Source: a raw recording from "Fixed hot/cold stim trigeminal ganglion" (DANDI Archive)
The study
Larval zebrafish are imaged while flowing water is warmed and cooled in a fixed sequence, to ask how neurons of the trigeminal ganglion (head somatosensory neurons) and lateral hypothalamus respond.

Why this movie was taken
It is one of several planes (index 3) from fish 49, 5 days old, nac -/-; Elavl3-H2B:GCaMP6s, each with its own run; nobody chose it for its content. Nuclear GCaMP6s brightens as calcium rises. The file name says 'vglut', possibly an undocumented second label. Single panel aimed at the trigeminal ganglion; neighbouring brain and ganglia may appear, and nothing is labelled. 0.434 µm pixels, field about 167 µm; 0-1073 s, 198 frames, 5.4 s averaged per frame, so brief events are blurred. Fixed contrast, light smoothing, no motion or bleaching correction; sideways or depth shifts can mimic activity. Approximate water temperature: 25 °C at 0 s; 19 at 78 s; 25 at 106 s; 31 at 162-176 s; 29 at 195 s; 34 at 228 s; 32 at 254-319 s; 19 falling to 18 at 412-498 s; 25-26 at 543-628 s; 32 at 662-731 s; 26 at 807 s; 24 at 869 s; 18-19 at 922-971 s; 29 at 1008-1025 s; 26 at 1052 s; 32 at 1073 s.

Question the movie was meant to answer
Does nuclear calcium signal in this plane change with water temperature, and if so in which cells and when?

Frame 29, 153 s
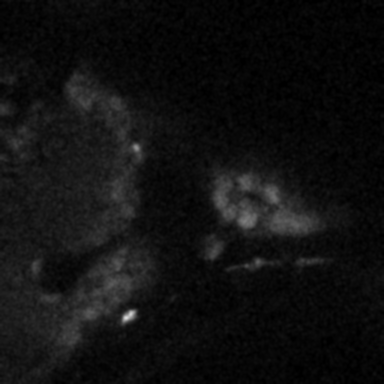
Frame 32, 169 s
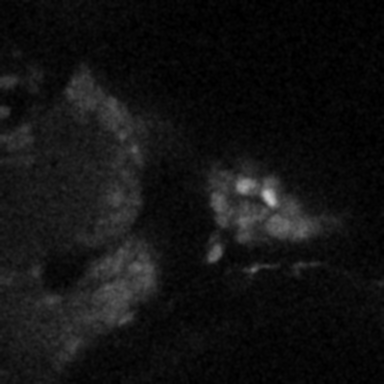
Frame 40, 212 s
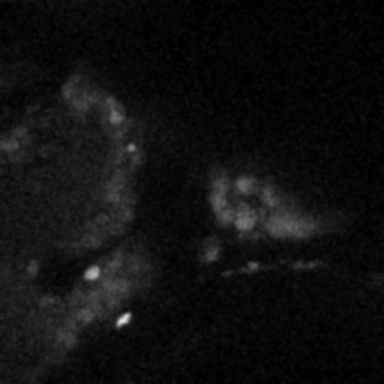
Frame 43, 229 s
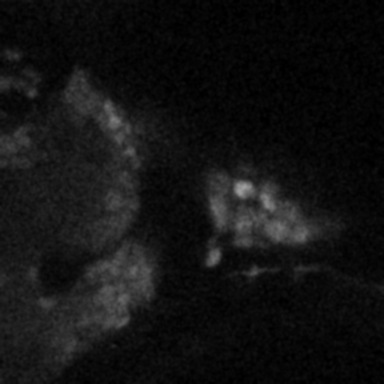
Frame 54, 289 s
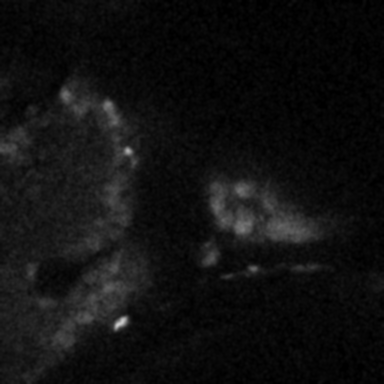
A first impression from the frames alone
Two adjacent trigeminal neurons report warming in sequence and with different range. Seen: the corner nucleus leads near 30-31 °C (158-169 s). The upper nucleus peaks later (about 180 s), then most strongly after the 34 °C peak (245 s), when the corner cell is only weakly raised. In filled sections at 25 °C (114-131 s and 550-577 s) both are clearly dimmer, while other ganglion nuclei look similar warm or cool. Inference: one cell may be an early, quickly adapting warm sensor and the other a slower or higher-threshold one, so neighbouring neurons could divide the warm range. Different depth of their skin endings could give the same delay.

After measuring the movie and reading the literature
Two neighbouring face-sensory neurons brighten at different times
In one recording from one larval zebrafish, two neighbouring face-sensory nuclei peaked about 16 seconds apart when the water was first warmed, and this survives correction for tissue movement, but the order is clear in only one of four warmings and a separate run does not confirm it.

What failed comes first. The order of the two nuclei is clear in one of four warmings. A fixed higher threshold for the upper nucleus is contradicted: it answers 30.7 C in the first warming, yet stands at only 1.08 times its matched cool level at 32.1 C in the third. In the one other movie where the same place could be approached, plane 2 of the same fish, the order at the mapped positions is reversed, although I cannot be sure that these are the same cells. Volumetric imaging, randomised ramps and Trpv1 staining are not available here, and I did not fit a derivative-plus-adaptation model.

What is seen is narrower. The tissue shifts in depth whenever the water is rewarmed, which alone doubles or triples both nuclei's brightness. After comparing each frame with cool frames of similar depth, one pair of probable trigeminal nuclei still differs. In the first warming the corner peaks at 2.0 times at 166 s and the upper at 1.56 times at 182 s. In the second the upper reaches 1.85 times at 248 s and the corner at most 1.38 after frame 42. Six control nuclei averaged 0.88-1.02 in these warmings. The onset order of the second warming is unreadable because the plane had moved off both cells. The peaks there fall as the water is slowly cooling, and in the fourth warming the corner rises during cooling, which does not fit a pure warming detector.

The pair is also not just two cells. The corner separates into at least two nuclei, and plane 2 shows another warm nucleus beside the upper one, so light from stacked neighbours may contribute.

A loosely similar contrast appears in plane 0 of the same fish: one nucleus fires briefly at the first warming and again in the fast fourth; another is nearly silent in the first but strong in the second. That second cell is also silent at 31.8 C in the third warming, against a simple threshold. Neither of two other fish gave a convincing pair. Multi-cell bursts in plane 0, one with a tissue jump, warn that movement or touch also drives this ganglion.

Adaptation, habituation, skin depth and channel type are untested inference. The archive record reports no results. The nearest paper I opened (PMC12633415) images zebrafish trigeminal neurons with noxious heat and chemicals, not warm-range timing; more relevant heat papers could not be opened. I conclude that the observation is real in this one recording, and that whether these neurons divide the warm range cannot be told.

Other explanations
1. Run-to-run or history effects (habituation, sensitisation, spontaneous firing), not fixed tuning: about 35%. FOR: the upper nucleus is nearly silent in warmings 3 and 4; plane 2's corner cell is already 2.2x its matched level at 25 C. AGAINST: warm-linked timing in warmings 1 and 2.

2. Light from another active nucleus above or below: about 20%. FOR: plane 2 has a displaced warm crescent next to the upper nucleus; the corner is more than one nucleus. AGAINST: the crescent is immediate and responds again in warmings 3 and 4, unlike main's upper nucleus.

3. Focus shift as the whole cause: about 8%. FOR: large and tied to each rewarming; matches are poorer in warming 4 (distance 8.2 against 4.6 for cool frames). AGAINST: same-depth cool frames are 1.5-2x dimmer, controls flat in warmings 1 and 2. It may still shape the apparent lag, because the upper nucleus rises as the plane moves in.

4. Touch, flow or swim-evoked firing: about 12%. FOR: plane 0 has multi-cell bursts at frames 30, 33 and 37, the last with a tissue jump. AGAINST: main's rises are graded over several frames in single nuclei.

5. Same sensor type with different skin depth or heat delay: about 15%, overlapping others. AGAINST: does not explain the opposite preference between warmings 1 and 2.

These overlap and do not sum to 100%.

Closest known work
Nearest opened: PMC12633415. Same: single-cell calcium imaging of larval zebrafish trigeminal neurons, with heat (>37 C) responses in trpa1b cells; 31.5 C is mildly aversive in behaviour. Differs: noxious heat and chemicals; the passages read contain no warm-range time courses or neighbour comparison. Left as new: only one pair's different timing and preference at 30-34 C.
PMC5912907 (opened): zebrafish trigeminal neurons differ in Trpa1-agonist sensitivity; chemical stimuli, no heat responses in the passages returned.
PMC5106201 (opened): neighbouring mouse DRG neurons differ in modality; 55 C and 0 C.
PMC9946826 (abstract only): warm and cool cells with distinct temporal properties, mouse cortex.
From memory, unread: Haesemeyer et al. 2018 (heat-evoked swimming; I recall trigeminal heat cells of differing kinetics) and Gau et al. 2013 (zebrafish Trpv1). The ids I tried were unavailable.

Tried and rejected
- Raw traces as evidence: depth alone changes these ROIs 2-3x.
- Plane 2's warm crescent as the same cell as main's upper nucleus: rejected, offset about 8 px and different dynamics.
- Plane 2's corner as a replicate: rejected, already bright at 25 C at 120 s and near display clipping. At mapped positions plane 2 gives the opposite order; not dismissed, and counted against the claim.
- Plane 0 frame 37 and fish 53 frame 36 multi-cell peaks: synchronous, movement-linked or misregistered.
- Fish 50 candidates: 1.4-1.9x in warming 1 with noisier baselines and no clear pair.
- First registration script failed on a keyword and was rerun.

PROJECTION, AVERAGING, EXCERPTING. Single planes, no projection. Averaging 13 raw frames (5.4 s) cannot create a three-frame lag but blurs onsets, and slow nuclear GCaMP6s blurs them further. Resizing, 1.2 px smoothing and two-photon depth blur can mix stacked nuclei. Display clipping affects plane 2 most. The reader's window (frames 30-49) excerpts the two warmings that fit best; the later two do not repeat the pattern.

